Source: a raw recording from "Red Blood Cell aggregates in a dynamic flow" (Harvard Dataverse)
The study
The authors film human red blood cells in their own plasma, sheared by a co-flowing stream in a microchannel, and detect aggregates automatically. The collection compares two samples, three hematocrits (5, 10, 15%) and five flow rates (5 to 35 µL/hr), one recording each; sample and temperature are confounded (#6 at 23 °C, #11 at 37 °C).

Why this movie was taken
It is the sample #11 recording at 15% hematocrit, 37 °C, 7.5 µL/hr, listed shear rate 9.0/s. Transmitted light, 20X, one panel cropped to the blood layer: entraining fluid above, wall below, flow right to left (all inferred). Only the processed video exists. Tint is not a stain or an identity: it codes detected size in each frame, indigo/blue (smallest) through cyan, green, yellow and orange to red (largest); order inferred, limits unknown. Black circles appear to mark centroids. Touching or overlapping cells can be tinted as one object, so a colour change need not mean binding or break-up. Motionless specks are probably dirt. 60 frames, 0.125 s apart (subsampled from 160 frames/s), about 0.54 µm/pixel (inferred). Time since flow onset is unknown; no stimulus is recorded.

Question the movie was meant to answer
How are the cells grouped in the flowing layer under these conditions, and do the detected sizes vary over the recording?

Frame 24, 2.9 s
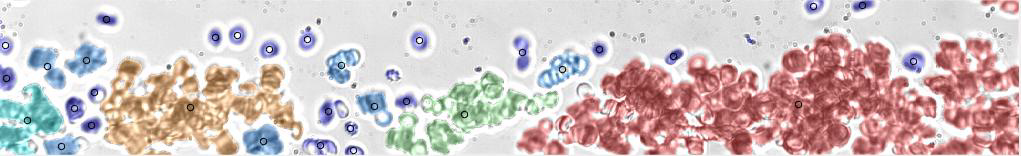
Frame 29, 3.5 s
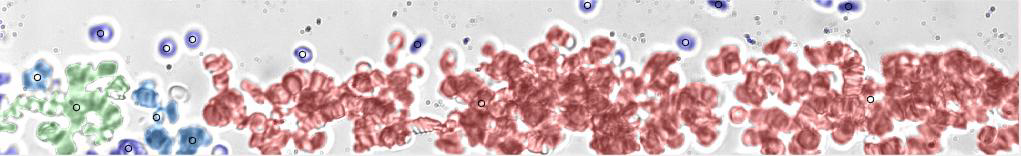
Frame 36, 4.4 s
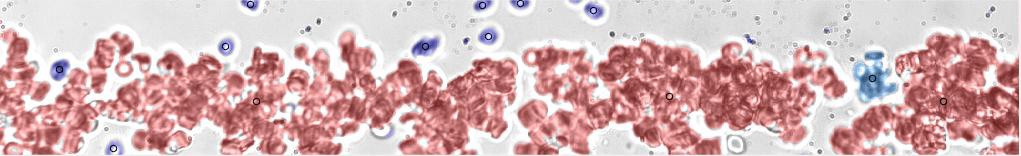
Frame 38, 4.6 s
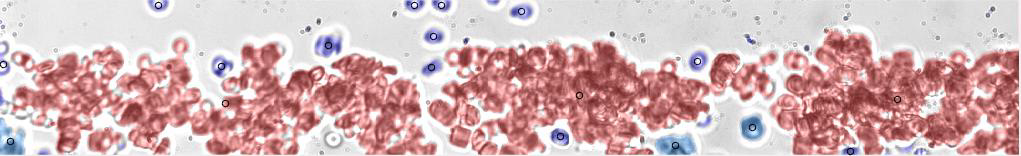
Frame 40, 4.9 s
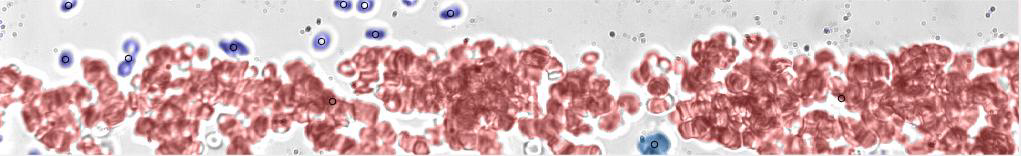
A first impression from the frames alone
Short rouleaux may be durable units that move between temporary clumps. Seen: a few ridged groups keep their close parallel ridges while overtaking neighbours, and one leaves its core and enters the next clump, whereas clump-to-clump junctions open and close within tenths of a second to about 0.5 s. Established: face-to-face stacking gives a large contact area. Inference: shear may exchange rouleaux among clumps rather than exchange single cells or dissolve clumps, a two-level aggregate that a single size value would miss. There are few examples, and depth overlap could mimic entry.

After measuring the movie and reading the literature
Red cell stacks pass slower cells while tumbling
In one film of sheared human blood, two short stacks of red cells each slid past slower cells, one of them turning as a unit for about a second, but whether any stack moves from one clump into another could not be seen.

The test that matters most could not be run: the film has no depth information, so joining a clump cannot be told from passing over it. Of one candidate transfer, none is shown.

Red cells in plasma stack face to face into rouleaux, which gather into clumps at low shear. The first reader saw ridged stacks that seemed to hold together while moving between clumps, and proposed that shear trades whole stacks.

Two stacks could be followed. The better one emerges at the front of a dense core in frame 50 and stays ridged to frame 57, about 0.9 s, turning roughly 60° with 3-5 visible ridges. The other, at the outer edge, is clear in frames 22-26 and then changes outline.

Both pass slower objects. In frame 25 the edge stack crosses a two-cell object moving less than half as fast; the overlay colours them as one, and in frame 26 they are separate. In frame 53 the main stack crosses a lone ring-shaped cell moving 18-20 px per frame against its own 52-55. This was seen by eye; automatic matching failed at the crossing. Passing at different depths is the natural reading, but is inferred.

For the clumps, the evidence is indirect. The main stack outpaces both the core (35-40 px per frame) and the clump ahead (mostly 37-44), without clear slowing up to frame 58. Its positions in frames 55-57 rest mainly on the eye. Its attachment before frame 50 and its fate after 58 are hidden. The group's later paper gives a 60 µm deep channel, a 4 µm depth of field, and overlap of aggregates in different planes as a limitation, so projection alone could produce the apparent transfer.

Greater durability of stacks is not established. One ridged row opens into two pieces by frame 55 and another grows in about 0.4 s, though overlap could contribute. In 114 ridged against 114 other patches, persistence above null was 0.083±0.012 against 0.093±0.013, with limited power. Clump-junction lifetimes were not measured. Four other recordings show stacks but move too far per frame to follow them.

Clumps built of rouleaux that break into smaller ones are already described, and survival at 9/s is expected against a model threshold of 80/s. The group's paper reports rouleaux, clusters and break-up, without timing stacks in the passages read. What remains new is a few hand-followed timings. Ordinary tumbling rouleaux seen in projection is the likeliest reading, about 70%; exchange with durable stacks, about 6%.

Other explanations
1. True exchange: B was bound in the core, peeled off and joined the next clump. About 8%. For: emerges at the core face, outline merges with the next clump. Against: near-constant speed across release and first overlap; it passes a ring on the way without visible capture.
2. B peels from the core but does not join the next clump. About 12%. For: first sharp at the core face in frame 50. Against: attachment unseen.
3. Same-depth overtaking in a height-dependent flow, with brief contact and no binding. About 10%. For: speeds vary with height. Against: overlapping images in frames 25 and 53 are hard to get at one depth.
Independent of these: apparent durability and splitting may partly reflect viewing angle and focus, especially A after 26 and C in 52. The size overlay merges overlapping objects (shown, frame 25), inflating apparent junction turnover; it does not create the grey ridges.

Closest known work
Nearest: PMC6053157 (passages opened). Same group, sample label and two-stream set-up; reports rouleaux, clusters, break-up and plane overlap. Left as new here: only the hand-followed timing of a few stacks, and no new mechanism.
PMC7560465 (passages opened): low-shear networks are made of column-like rouleaux and break into smaller rouleaux and single cells. Same two-level idea; a continuum model, no stack tracking.
PMC12435781 (passages opened): simulations with a normal disaggregation threshold of 80/s. No clump exchange in the passages read.
PMC5554189 (listed; not opened): rouleau shapes at equilibrium, no flow exchange in the opening shown.
PMC2254372 and PMC3949293 (tried, unavailable): contents not checked.

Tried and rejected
Ridge orientation by structure tensor: low coherence (0.05-0.20), not used. Row-strip cross-correlation: mixes depths and reads below tracked speeds, a guide only. Unguided tracks of the lone cell after frame 53, of B before 49 and after 55, and of the doublet after 24 jumped to other features and were replaced by direct views. Automatic matching of the ring through B failed at the crossing. The ridged-patch persistence test was null with limited power. Stack tracking in other movies was abandoned. Depth imaging and junction lifetimes at 160 frames/s cannot be obtained from this file.

